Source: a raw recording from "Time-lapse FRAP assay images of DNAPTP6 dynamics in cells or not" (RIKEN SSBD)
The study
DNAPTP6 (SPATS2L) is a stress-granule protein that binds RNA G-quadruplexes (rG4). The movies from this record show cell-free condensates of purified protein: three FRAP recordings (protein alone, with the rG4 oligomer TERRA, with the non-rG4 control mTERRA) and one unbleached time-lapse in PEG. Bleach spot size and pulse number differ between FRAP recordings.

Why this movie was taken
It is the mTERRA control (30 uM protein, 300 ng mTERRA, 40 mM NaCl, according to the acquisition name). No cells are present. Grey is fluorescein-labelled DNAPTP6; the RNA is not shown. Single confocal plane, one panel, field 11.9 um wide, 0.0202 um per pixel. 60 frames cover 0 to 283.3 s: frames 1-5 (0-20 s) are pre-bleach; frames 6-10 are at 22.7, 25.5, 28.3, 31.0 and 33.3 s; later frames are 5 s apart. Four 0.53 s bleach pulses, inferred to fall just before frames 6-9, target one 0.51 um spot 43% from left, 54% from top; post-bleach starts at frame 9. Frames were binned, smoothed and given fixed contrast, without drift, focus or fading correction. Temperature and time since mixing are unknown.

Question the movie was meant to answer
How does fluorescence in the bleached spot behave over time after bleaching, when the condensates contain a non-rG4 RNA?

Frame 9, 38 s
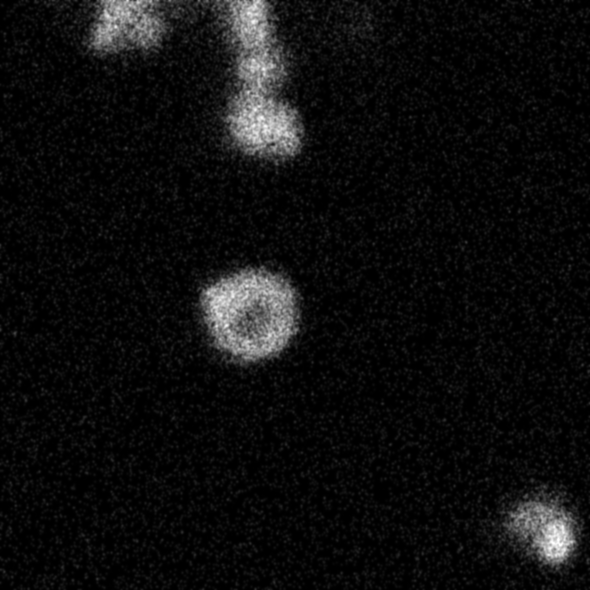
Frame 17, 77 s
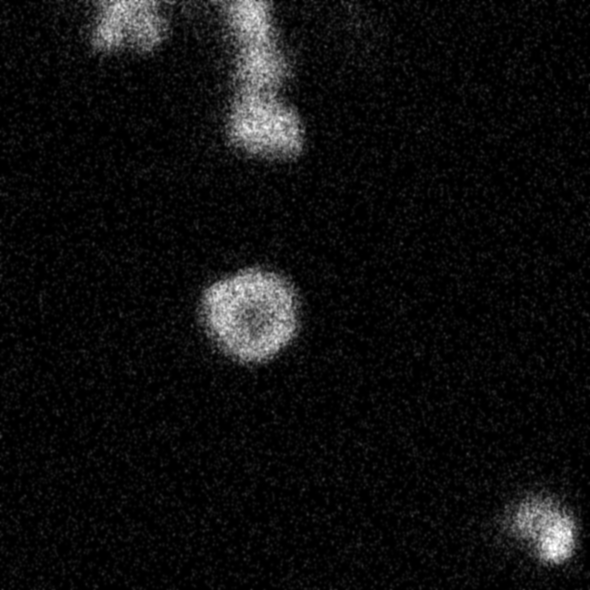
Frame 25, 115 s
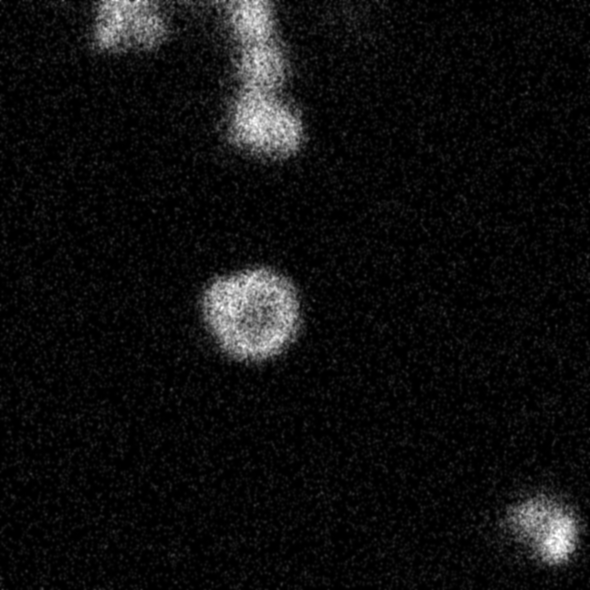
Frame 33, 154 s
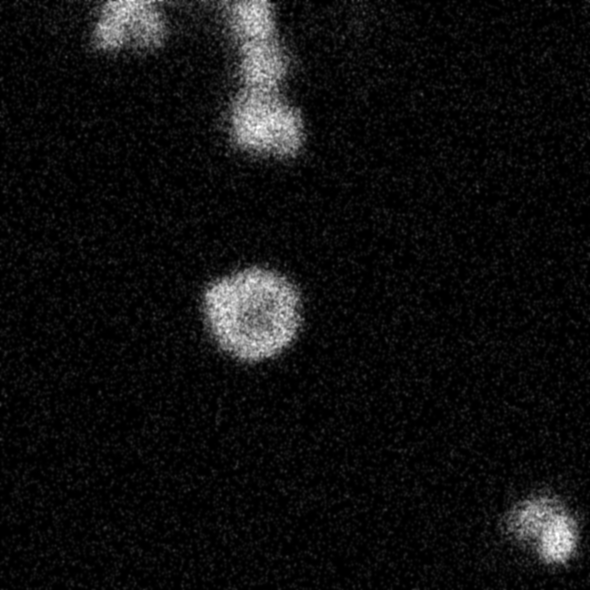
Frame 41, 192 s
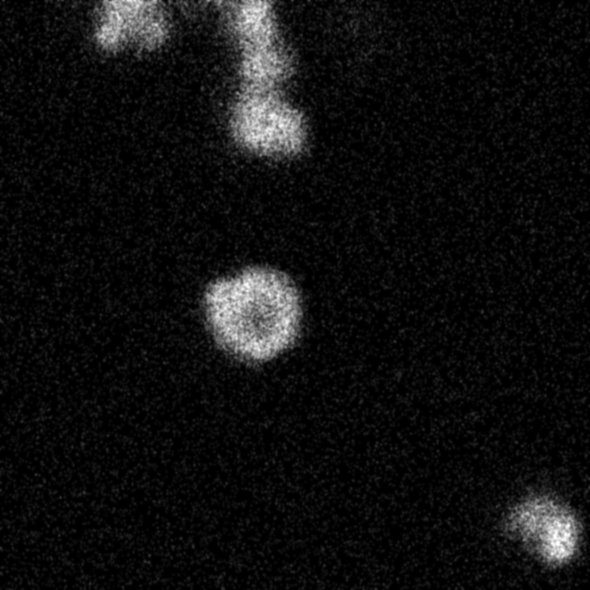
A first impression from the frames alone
DNAPTP6 mixes very slowly and incompletely even though the RNA is the non-rG4 control. The dim core is still visible about 252 s after the last pulse, although unbleached protein lies only a few tenths of a micrometre away. Measured against the unbleached neighbours, it rises only from about 43% to 55% of its original signal, with no clear plateau. A freely flowing liquid would be expected to refill so small a spot within seconds. The inference is a gel-like or very viscous interior that does not require an rG4 fold in the added RNA. The earlier comparison with the sister recordings suggests slower recovery here than with protein alone. If that holds, general RNA binding, and not rG4 recognition, could be stiffening the condensate. Age since mixing or bleach settings could explain the same difference.

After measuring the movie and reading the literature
Bleached droplet core refills slowly, RNA role unproven
In one test-tube droplet of the stress-granule protein DNAPTP6 mixed with a control RNA that cannot form G-quadruplexes, a tiny bleached spot is still dark four minutes later, but single droplets with G-quadruplex RNA or no added RNA also refill slowly, so these recordings cannot show that RNA causes the stiffness.

No test here can isolate the RNA: there is one condensate per condition, with different bleach dose, unknown age, and a protein-alone sample noted as SUMO-DNAPTP6 without Mg.

What is seen is a bleached core that stays dark. In the one mTERRA condensate, the registered core falls to 0.40-0.43 of its pre-bleach signal and ends at 0.60, or about 0.55 after correcting for neighbours that brighten by 7-10%. The reader's numbers hold. Two qualifications matter. Bleaching removed about 22% of the condensate's in-plane signal, so internal mixing could restore only about 0.78. And the contrast is still closing over the last 100 s, so slow is shown but incomplete is not.

Core over surrounding ring closes by 26±3% at 220-260 s whichever core and ring are chosen (25-28%). Target edge sharpness is constant, and a blur test shows defocus could supply at most about 2%. Frame binning, smoothing and fixed contrast act on scales far below the hole and cannot create it. The hole becomes shallower without widening while the whole object brightens from 0.79 to 0.90. This counts against simple in-plane diffusion as the source of the whole rise; refill from solution or out of plane, or dye recovery, may contribute (inference).

Slowness is not special to the control RNA. It appears in 4 of 4 spots on 3 condensates. At 40-60 s the closures are 10±4% (mTERRA), 19±4% and 15±2% (TERRA) and 29±3% (protein alone). Protein alone is therefore faster than both, and blur explains only about 5 points of its 29. Later it loses focus, and blur could supply about 37 of its final 93 points. mTERRA and TERRA cannot be separated before 90 s. Disc simulations place effective diffusion near 1e-4, 2e-4 and 4e-4 um2/s, against 0.009-0.07 for PGL-3 and 0.01 for TERRA-LSD1. Necked and bent bodies barely change shape, which fits a viscous or gel-like material, although glass could pin them.

The claim that slow mixing needs no rG4 in the added RNA is supported only weakly, because slow mixing also occurs with no added RNA. RNA-driven stiffening is untested.

The files are named for Fig. 4B, so the source very probably plots these recoveries. The likely paper, Asamitsu 2023, could not be opened. The nearest paper read is SERF2, where rG4 and non-rG4 hairpin RNA give similarly slow droplets; hnRNPA1 goes the other way and FUS solidifies only with G4-RNA. This is an ordinary slow condensate with an unreplicated hint about RNA.

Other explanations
1. Bleach dose or photo-crosslinking. For: nominal exposure 0.52 s (alone), 2.1 s (mTERRA), 3.2 s (TERRA); the fastest movie had the least light. Against: TERRA had more than mTERRA and is not slower. Laser power unknown. 0.25 as the cause of the difference.
2. Age since mixing, batch or prep (protein alone is noted SUMO-DNAPTP6, no Mg). Unrecorded, untestable here. 0.25-0.3.
3. Focus drift makes the sisters look faster. Seen: edge width 7.1 to 11.2 px (alone), 7.9 to 10.0 (TERRA), 6.4 to 6.6 (mTERRA). Synthetic blur of the first post-bleach frames to those edge widths closes about 37%, 8% and under 2% of the contrast. It explains much of the late gap, but not the gap at 15-60 s. A real shift in z is not the same as blur, so some uncertainty stays. 0.15 as the main cause.
4. Refill from solution or out of plane, or reversible fluorescein dark states, drives the small rise. For: hole width unchanged, whole object 0.79 to 0.90, unbleached neighbours up 7-10% (the last could also be a slow focus or detector change). This would make in-plane mixing slower still. 0.5 as a contributor.
5. Condensate-to-condensate variation; one per condition. 0.3.
(Rivals 1, 2 and 5 overlap.)

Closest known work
PMC12480911 (opened), nearest: SERF2 droplets with rG4 RNA recover with half-times of 49-79 s, and with the non-rG4 hairpin TAR also about 49 s; unstructured RNA gives more fluid droplets. G3BP1 condensates alone under crowding: about 450 s. Same: slow FRAP in an rG4-binding stress-granule protein, and slowing that does not require a G-quadruplex. Different: other protein, PEG, replicated droplets. Left as new: only that one DNAPTP6 condensate with mTERRA behaves this way, and that may already be in the source's Fig. 4B.
PMC12019227 (opened): nucleic acids make hnRNPA1 droplets more fluid; opposite direction.
PMC8567205 (opened): FUS liquid-to-solid transition with G4-RNA, not random RNA; opposite on rG4 dependence.
PMC10925046 (opened): TERRA-LSD1, D about 0.01 um2/s, roughly 100 times faster than here.
PMC8580480 (opened): PGL-3 D 0.009-0.070 um2/s and a spatial FRAP method.
PMC2579992 (opened): SPATS2L/SGNP cell biology; passages returned contain no FRAP.
PMC12636609 (opened): FUS with rG4; no match for FRAP or DNAPTP6.
PMC9956113: probable source, attempted, unavailable.

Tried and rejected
Fixed-scale diffusion fits on real masks: misfit, because whole-object intensity changes. Gaussian hole fit for protein alone fails after about 90 s (sigma and baseline run away), so its late values were dropped. Single-exponential plateau (mTERRA amplitude 0.215, tau 178±62 s) not used as a mobile fraction, since the signal still climbs. Defocus as the cause of the persistent core in the main movie: rejected. Lateral drift and saturation: too small. Withdrawn from my first draft: that mTERRA is slower than TERRA at every window; with a 0.15 um core, mTERRA 11±4% equals TERRA spot 2 10±5% at 40-60 s. Null ratios on unbleached sister objects, most of them cut by the frame edge, small or losing focus, wander by up to 0.16 (TERRA movie), so small late differences in that movie are unreliable. Hole widening: absent in mTERRA; modest in one TERRA spot (0.43 to 0.47-0.50 um), absent in the other. The PEG time-lapse was not offered.

